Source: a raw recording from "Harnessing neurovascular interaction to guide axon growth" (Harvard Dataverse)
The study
The authors grow microvessels from human brain endothelial cells (hCMEC/D3, unlabelled) and GFP-labelled human brain pericytes in a collagen/hyaluronan hydrogel inside a microfluidic device, with or without interstitial flow, for use in spinal cord repair. No neurons or axons are described in this assay.

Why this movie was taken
It is one of many stage positions recorded for a barrier assay. 4-kDa FITC-dextran is perfused through the gel, outside the vessels, with or without thrombin. The file name indicates static culture (read as grown without flow) and names no thrombin; day 5 per the paper. Cells and dye are inferred from the paper. Grey is 488 nm fluorescence: GFP (bright cells) and dextran (diffuse) share one channel; dye-excluding cells or lumens look dark. Single confocal plane, 0.82 µm/pixel (field about 630 µm wide). 72 frames, 60 s apart: frames 1-60 are 0-59 min; after a pause, frames 61-72 are 65.4-76.4 min. Perfusion onset and pump rate are unrecorded. Smoothed, fixed contrast, gamma 0.7, not registered, so gel or focus drift can move cells or take them out of plane. A field need not contain a lumen.

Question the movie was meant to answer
How does dextran fluorescence change over time in the gel and within any vessel lumens in the plane?

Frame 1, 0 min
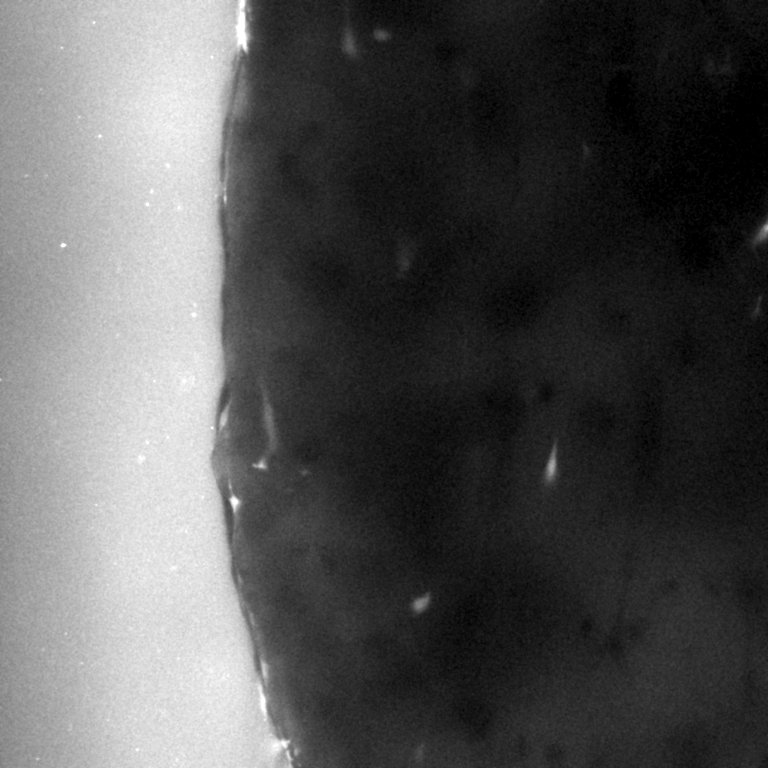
Human brain endothelial cells and pericytes share a collagen/hyaluronan gel, where endothelial cells can assemble into tubes and pericytes can settle against them. In brain vessels, tight junctions between endothelial cells limit the paracellular passage of small solutes, and pericytes help maintain that seal. The assay places 4-kDa FITC-dextran outside the vessels: it should spread through the water-filled gel within minutes to tens of minutes, while a sealed lumen should stay darker for longer.

At this moment the dextran is still largely confined to what is probably the fluid channel beside the gel. Fluorescence drops steeply at the gel face, to about a sixth of the channel level in the gel just behind it. That haze could be early entry or out-of-focus light, but a similarly faint haze deep in the lower right lies too far from the channel for simple blur. Since so small a dextran should diffuse about 100 µm in a minute or so (its diffusion coefficient in water is near 1.3–1.5 × 10⁻⁶ cm²/s [PMC3821608]), either the dye has only just arrived or something slows it at the face. A thin, dye-excluding layer with bright, elongated cells lines this edge, probably flattened endothelial cells and GFP pericytes, but the frame cannot show that it is continuous or sealed.

Deeper in, scattered spindle-shaped bright cells are probably pericytes. The vague dark patches could be unlabelled cells or uneven gel; no lumen can be identified with confidence.

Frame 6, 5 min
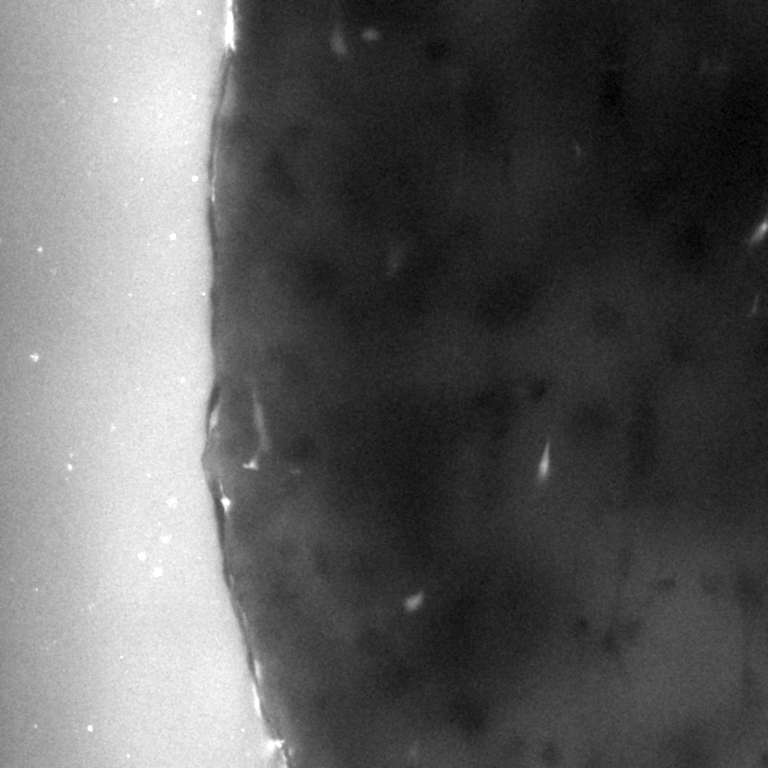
Dextran is entering the gel: the matrix just behind the face brightens by about a third over five minutes, while the gel far from this face, toward the lower right, roughly doubles and now matches it. The steep drop at the face persists. A free 4-kDa dextran could diffuse a few hundred micrometres in this time, which would have blurred that step, so recent arrival alone now looks a weaker explanation. The face may resist entry, perhaps through its lining of flattened cells, although a gel zone that holds less dye, or transmits less of its light, could also keep a step. The strong distant brightening suggests that dye also arrives from another side or from outside this plane.

Several dark patches stand out better against the brighter gel, as dye-excluding cells or lumens would, but none has a clear vessel outline. The face moves about 6–10 µm toward the channel, the mid-gel pericytes about 6 µm and the farthest pericyte only about 2 µm. The pericytes keep their arrangement, so this is drift plus some gel deformation, not migration.

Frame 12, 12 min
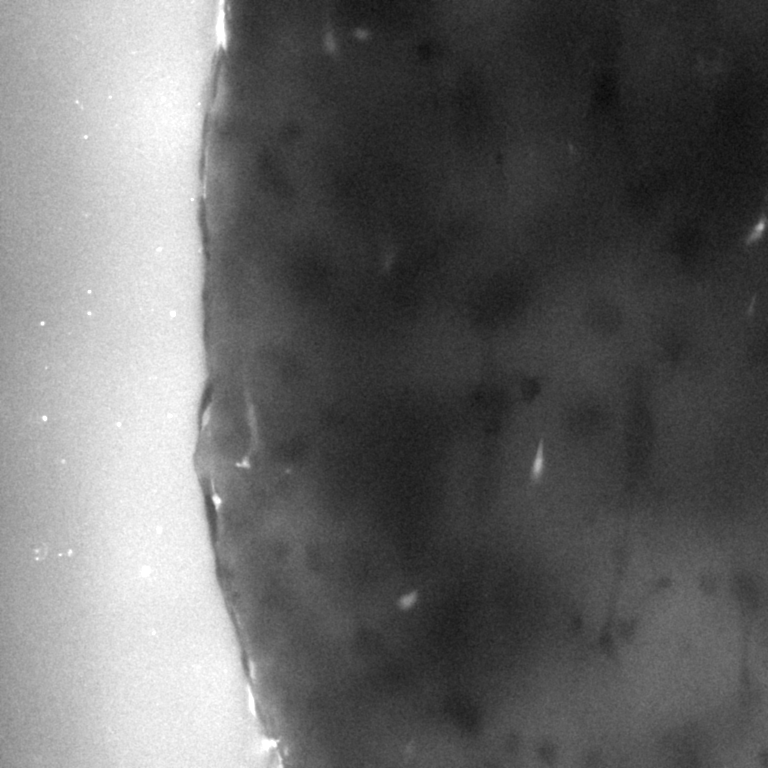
Dextran keeps building up across the gel. Over these six minutes the matrix behind the face gains about a quarter, the lower-right gel nearly half, and the dimmest gel farthest from the face about doubles. No sharp front advances from the face, and the step there stays steep. This fits resisted entry at the face plus supply from another side or from above or below the plane; lower dye partitioning into the gel could also hold the step. At the small bulge, the dark lining is interrupted and a grey haze lies behind it, perhaps a gap between the lining cells, though it was already there at 5 min and no plume spreads from it.

Against the brighter matrix, thin dark strands and a small branched patch in the lower right stay dye-poor. They are probably unlabelled endothelial cells or cords, but a sealed lumen cannot be distinguished from cell bodies.

The face moves about 5–7 µm toward the channel, the mid-gel pericytes about 5 µm and the farthest about 3 µm, so slight gel swelling or bowing may add to drift.

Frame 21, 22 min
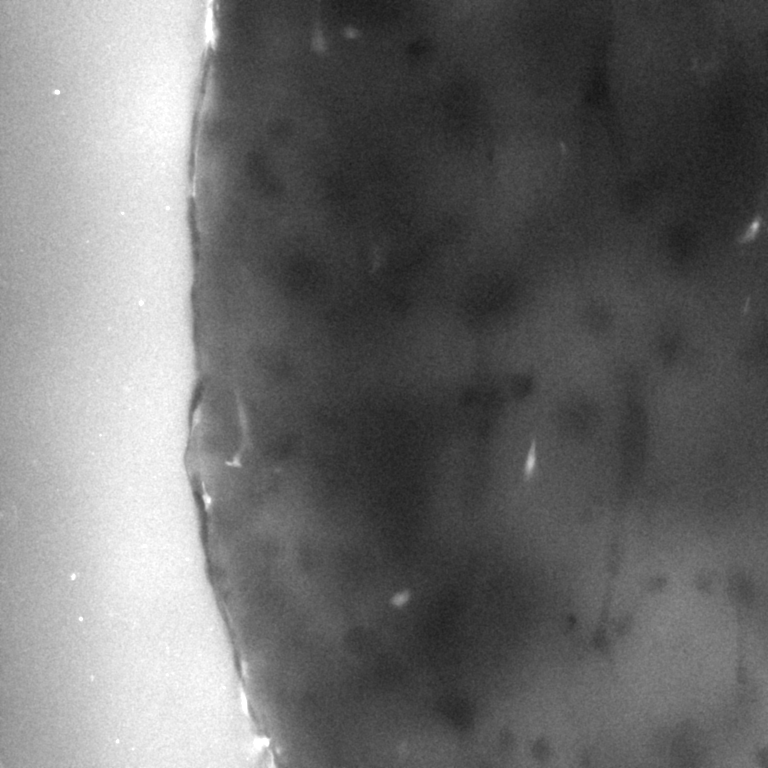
Dextran continues to accumulate, now mainly in the deeper gel. Over nine minutes the matrix behind the lining gains only about 15%, while the lower-right gel gains about a quarter and the far upper gel about half. Deep gel thus lags the zone behind the lining, as it would if dye spreads inward over hundreds of micrometres, yet no sharp front is seen. The lower right is now brighter than the gel behind the lining, so it is unlikely to be fed through that zone alone. The channel stays bright and its particles change position from minute to minute, so the dye outside does not appear depleted. Freely entering 4-kDa dextran should by now have softened the step at the face; its persistence favours a resistive lining, low partitioning or weak signal from the gel edge. The interrupted lining at the bulge still feeds no visible plume, weakening the idea of a major leak there.

The lining shifts about 6–9 µm toward the channel, the mid-gel pericytes about 6 µm and the farthest about 4 µm. This repeated gradient strengthens the case for gel stretching, perhaps by swelling or pressure, on top of stage drift; pericyte migration is not evident.

The thin strands and branched patch remain dye-poor and show a little more clearly. Intact endothelial cells would also exclude dextran, so this does not yet demonstrate a sealed lumen.

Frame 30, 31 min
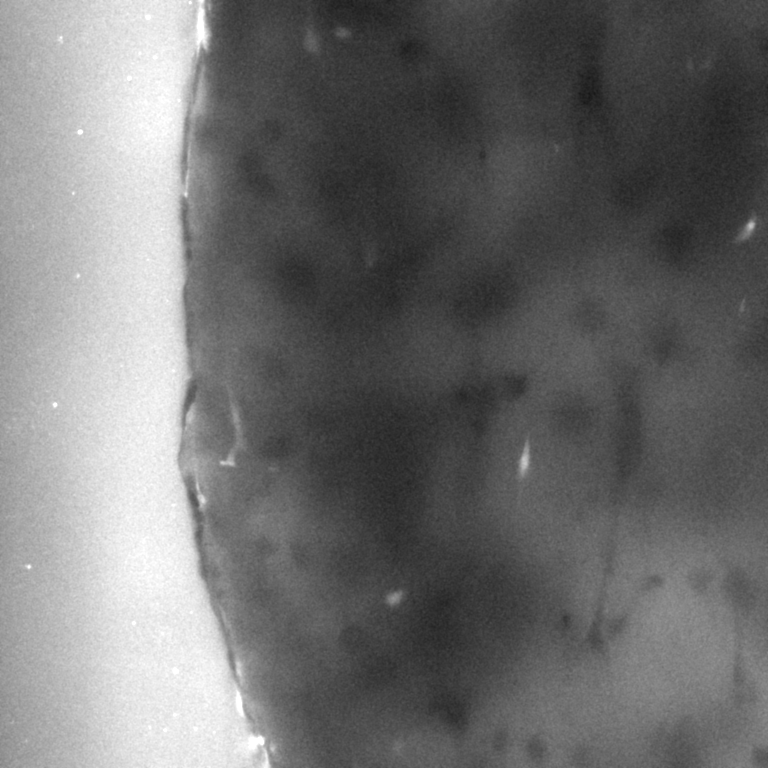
Dextran behind the lining levels off while the deep gel keeps filling. Over these nine minutes the matrix near the face gains only about 3–5% and sits near 30% of the channel's brightness, but the lower-right gel gains about 12% and the far upper gel about a quarter. A resistive lining alone should let the zone behind it keep filling toward the channel level, so its early levelling needs something more: low dye partitioning there, loss of light in that zone, or entry balanced by spread into the deeper gel. Dilute collagen (2.5 mg/mL) admits even much larger solutes almost fully [PMC13492384], so strong exclusion of a 4-kDa dextran would be unexpected unless this gel is dense.

The brighter and darker zones also keep their pattern. Free 4-kDa dextran should even out differences across 100 µm in minutes, so this patchiness probably reflects dye-excluding cells, uneven gel or shadowing more than dye gradients. The bright lower-right region is therefore ambiguous evidence for a second entry side.

The lining moves about 5–6 µm toward the channel, the mid-gel pericytes about 5 µm and the farthest about 3.5 µm, a weaker gradient than before. The thin strand leading to the branched patch stays dye-poor, but shows no resolved lumen.

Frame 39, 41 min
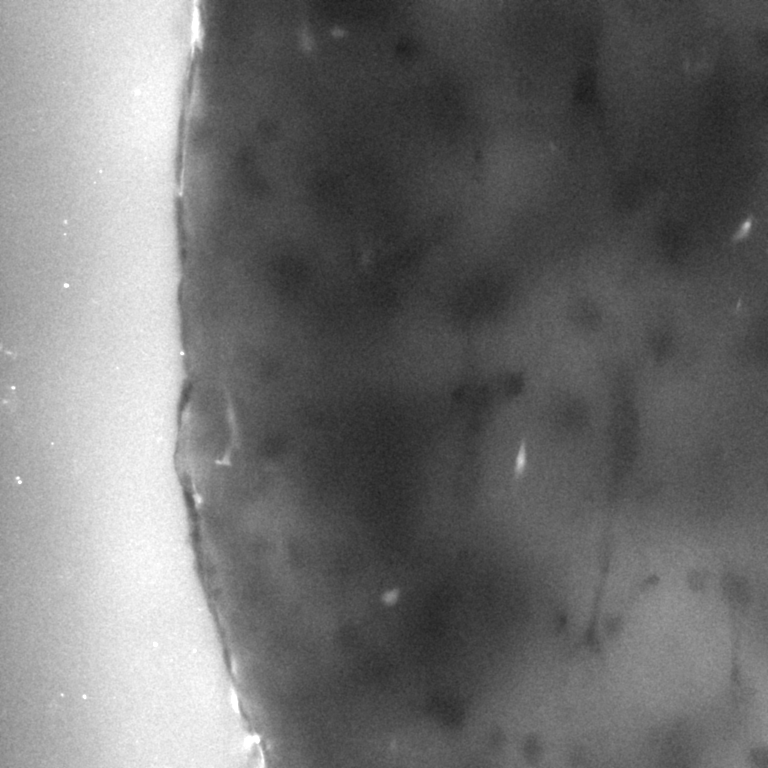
Dextran near the lining is at a standstill, while the deep gel still fills slowly. Over these nine minutes the matrix behind the lining holds at about 30% of the channel's brightness, but the lower-right gel gains about 4–5% and the far upper gel about 12%. The step at the face stays steep, and the channel's particles are replaced from frame to frame, so the dye supply has not obviously run out. Near the face, dye therefore looks close to steady state, whether set by partitioning, by loss of light there, or by entry matched by spread into deeper gel. Continued deep filling shows that the gel as a whole has not equilibrated, so very slow entry remains possible.

The lining and pericytes, including the deepest one, shift about 3–5 µm toward the channel. With the earlier gradient nearly gone, this interval looks mostly like drift, so gel stretching has slowed or was overstated.

The branched patch and thin strands remain dye-poor, consistent with endothelial processes that exclude dye, but no lumen is resolved.

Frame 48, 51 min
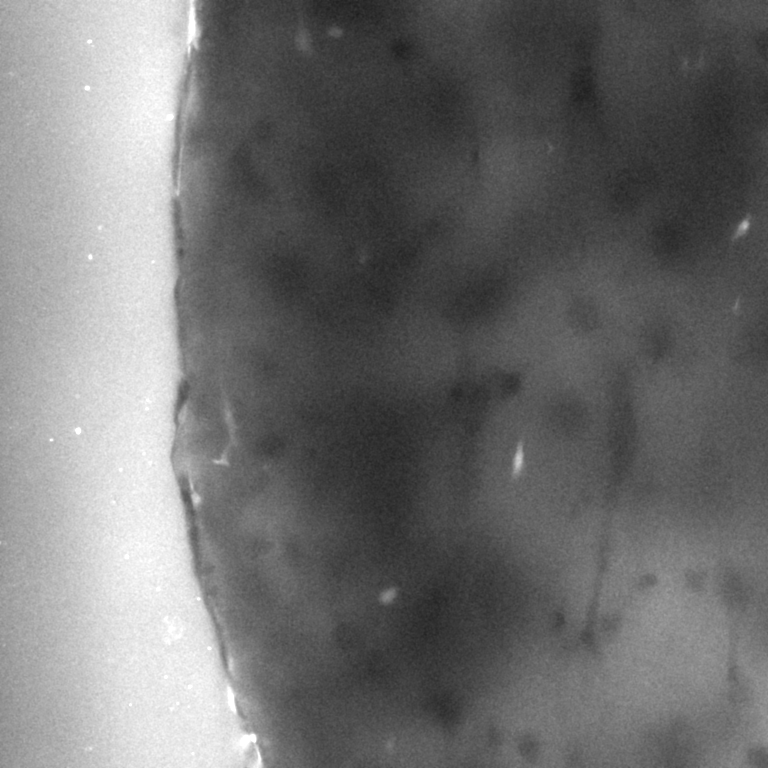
Dextran behind the lining holds its plateau, while the deep gel is still gaining, though ever more slowly. Over these nine minutes the matrix near the face keeps the same ratio to the channel, both dimming by about 1–2%, whereas the lower-right gel gains about 3% and the far upper gel about 6%. The step at the face is still steep. A steady ratio near the face and continued filling beyond it suggest that the two zones are not limited in the same way; a lining that leaks slowly, entry balanced by spread inward, and weak signal from the gel edge all remain possible.

At the bulge, the dark lining and the haze behind it look much as before, and no dye spreads from the pocket into the gel beyond. There is no sign that the lining cells are separating.

The lining and the pericytes at all depths move together by only about 2–3 µm toward the channel, mostly drift, so pericyte migration is still not evident. The thin strand and branched patch remain dye-poor, probably endothelial processes, with no lumen resolved.

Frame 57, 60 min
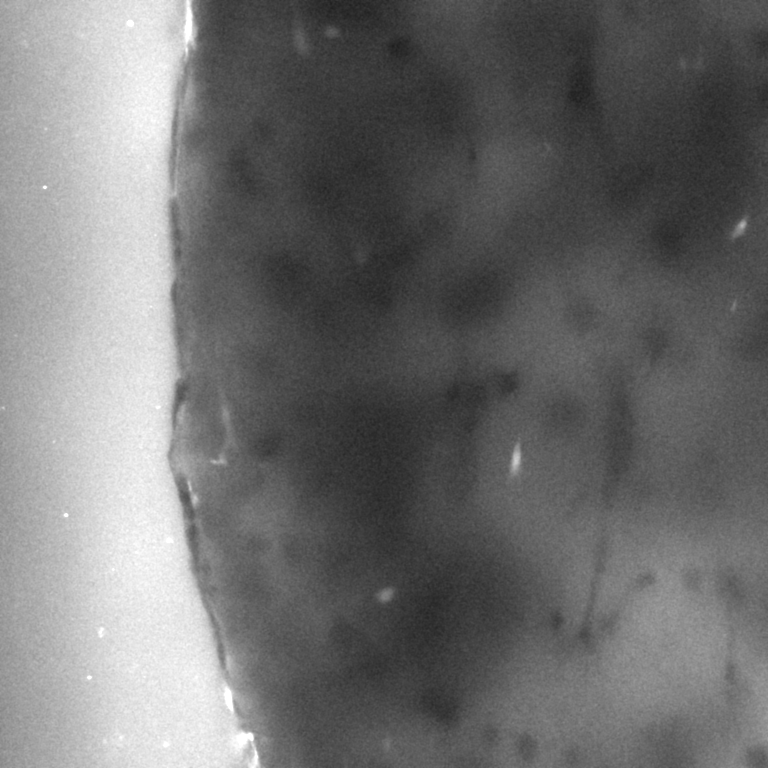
Dextran stays at its plateau behind the lining, and the deep gel is nearing its own: over nine minutes the near-face matrix keeps about 30% of the channel's brightness, while the lower-right gel gains about 2% and the far upper gel 4–5%. Particles in the bright channel keep being replaced. The zone behind the lining has now held its ratio for nearly half an hour beside a full dye source, while deeper gel filled late. This plane alone cannot separate low partitioning or loss of light near the face from slow leakage, or from entry balanced by spread elsewhere.

The lining cells at the bulge keep their arrangement, and no dye spreads from the pocket behind them. The GFP-bright process bordering the pocket fades somewhat, while the deepest well-focused pericyte keeps its brightness, so the process is probably slipping out of focus rather than retracting.

The lining and pericytes at all depths shift together by only about 2 µm toward the channel, which is mostly drift, and the pericytes keep their shapes. The strand and branched patch remain dye-poor, probably endothelial processes, but resolve no lumen wall, so barrier function of a vessel still cannot be judged here.

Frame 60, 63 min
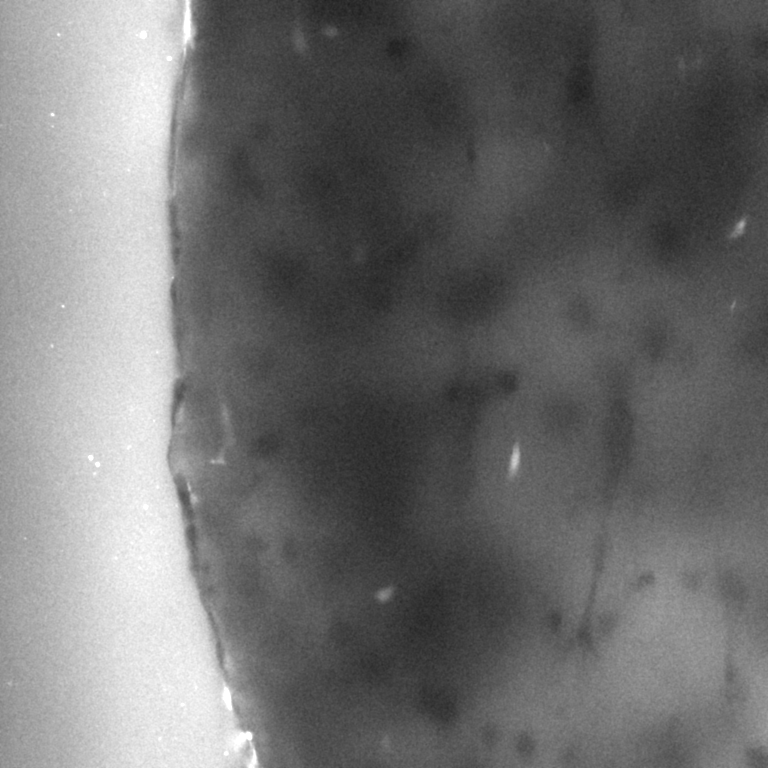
Dextran holds its level over these three minutes: the matrix behind the lining and the deep gel change by no more than about 1–2%, and the step at the face stays steep. Fresh particles appear in the channel in every frame, so fluid there is still moving and the dye supply looks intact. So short an interval cannot separate weak uptake near the face from very slow leakage, but it shows no sudden loss of the lining's integrity. At the bulge the lining cells keep their arrangement and no dye spreads from the pocket.

The lining and the pericytes at all depths shift together by only about 1 µm, as drift would produce, and the strand and branched patch stay dye-poor with no lumen resolved.

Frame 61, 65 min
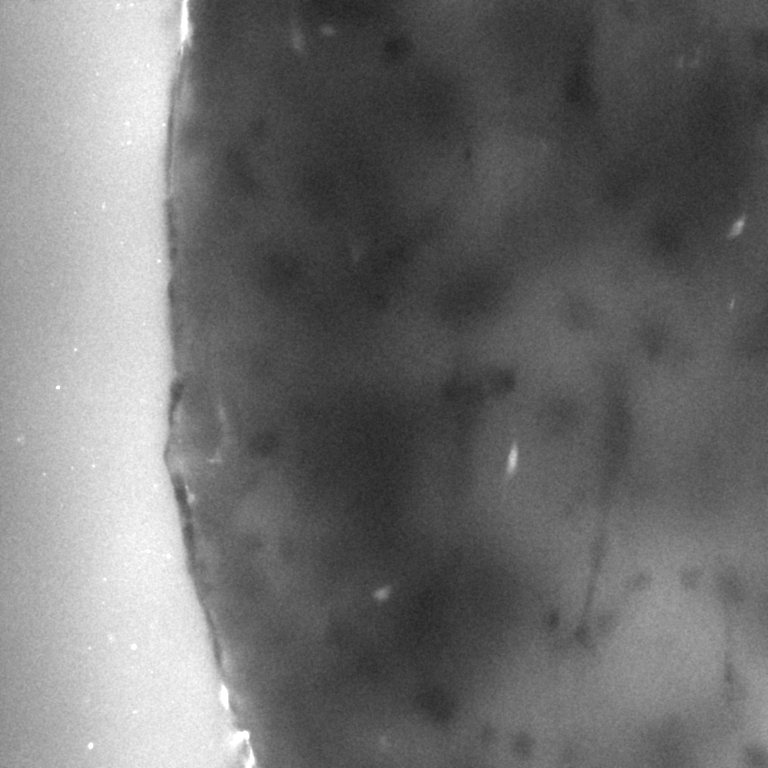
Dextran in the deep gel gains another 3–5% across the recording pause, which makes this step about six minutes long, while the gel behind the lining holds its ratio to the slightly dimmer channel. The deep gain fits the last of the slow filling, though a small focus shift or recovery from bleaching during the pause could contribute. The step at the face stays steep beside a bright channel with new particles in view, and nothing suggests that the lining is failing.

The lining moves about 2–2.5 µm toward the channel and the farthest pericyte about 1–2 µm. That is mostly drift, perhaps with slight gel stretching, though so small a difference is near the measuring limit. The pocket's bright border stays weak at the bulge, continuing its slow fading, and no plume spreads from it, so the fading is not evidence of a new gap. The dark mid-gel patch keeps its two rounded lobes. They could be neighbouring unlabelled cells that exclude dye, but neither shows a lumen wall.

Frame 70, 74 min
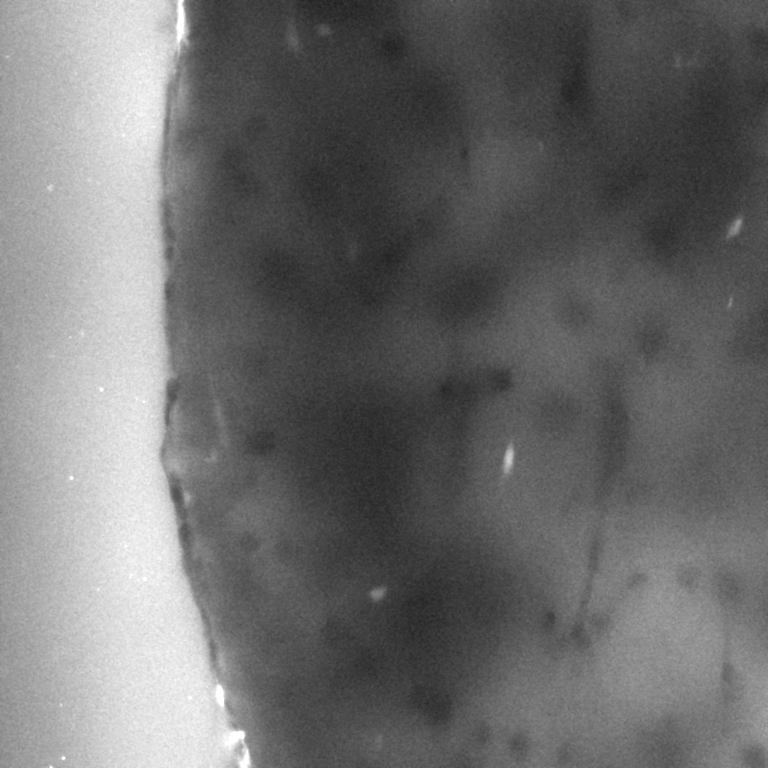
Dextran in the deep gel is now flat too: over these nine minutes it changes by no more than about 2%, while the gel behind the lining and the channel beside it both dim by about 3–4% and keep their ratio. The whole field has therefore reached a near-steady pattern, first behind the lining and only later in the depth. That order does not by itself reveal why the gel edge stays so far below the channel: low partitioning or loss of light there, very slow leakage, or entry balanced by loss elsewhere all remain possible.

The lining and the mid-gel pericytes shift together by about 3 µm toward the channel and the farthest pericyte by about 1–2 µm, mostly drift. At the bulge, the GFP-bright border of the pocket continues to fade, probably a pericyte process slipping out of the focal plane, and no dye spreads beyond it.

The two mid-gel lobes remain joined by a dark band, so they may be touching cells or one elongated cell. Without a resolved lumen, vessel barrier function cannot be judged here.

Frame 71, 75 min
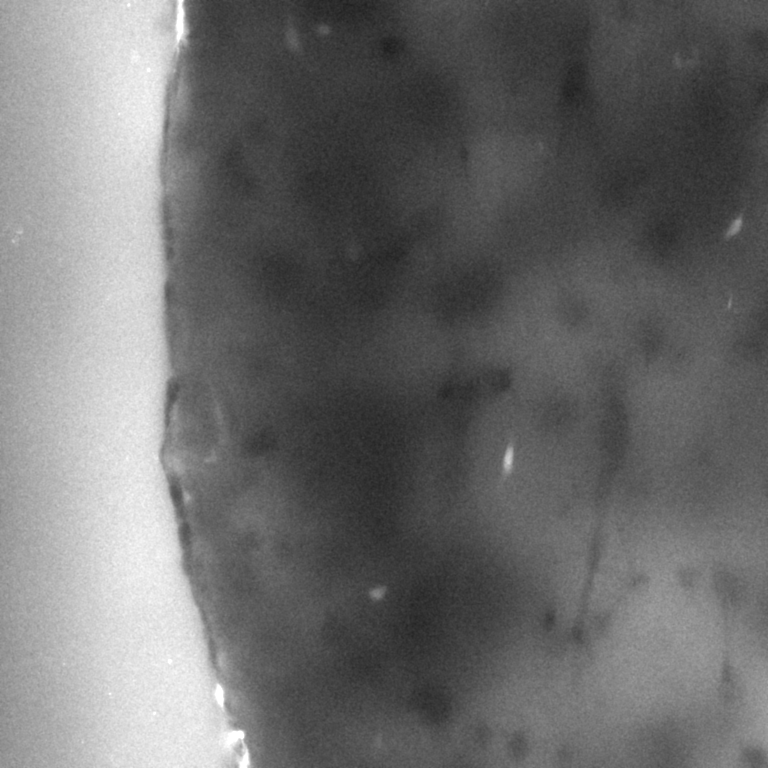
Dextran stays at its plateau over this last minute: the gel beside the lining and the deep gel keep their brightness, and the step at the face stays steep while channel particles continue to be replaced. One minute cannot separate weak uptake near the face from very slow leakage, but the lining shows no sudden failure.

The lining and pericytes hold position to within about 1 µm, so neither gel movement nor migration is evident. At the bulge, the faint GFP-bright border of the pocket is unchanged, and no dye spreads beyond it.

The joined mid-gel lobes and the thin dark process in the lower right also look the same. Both are probably dye-excluding endothelial cells, but no lumen is resolved, so this field still gives no measure of vessel barrier function.

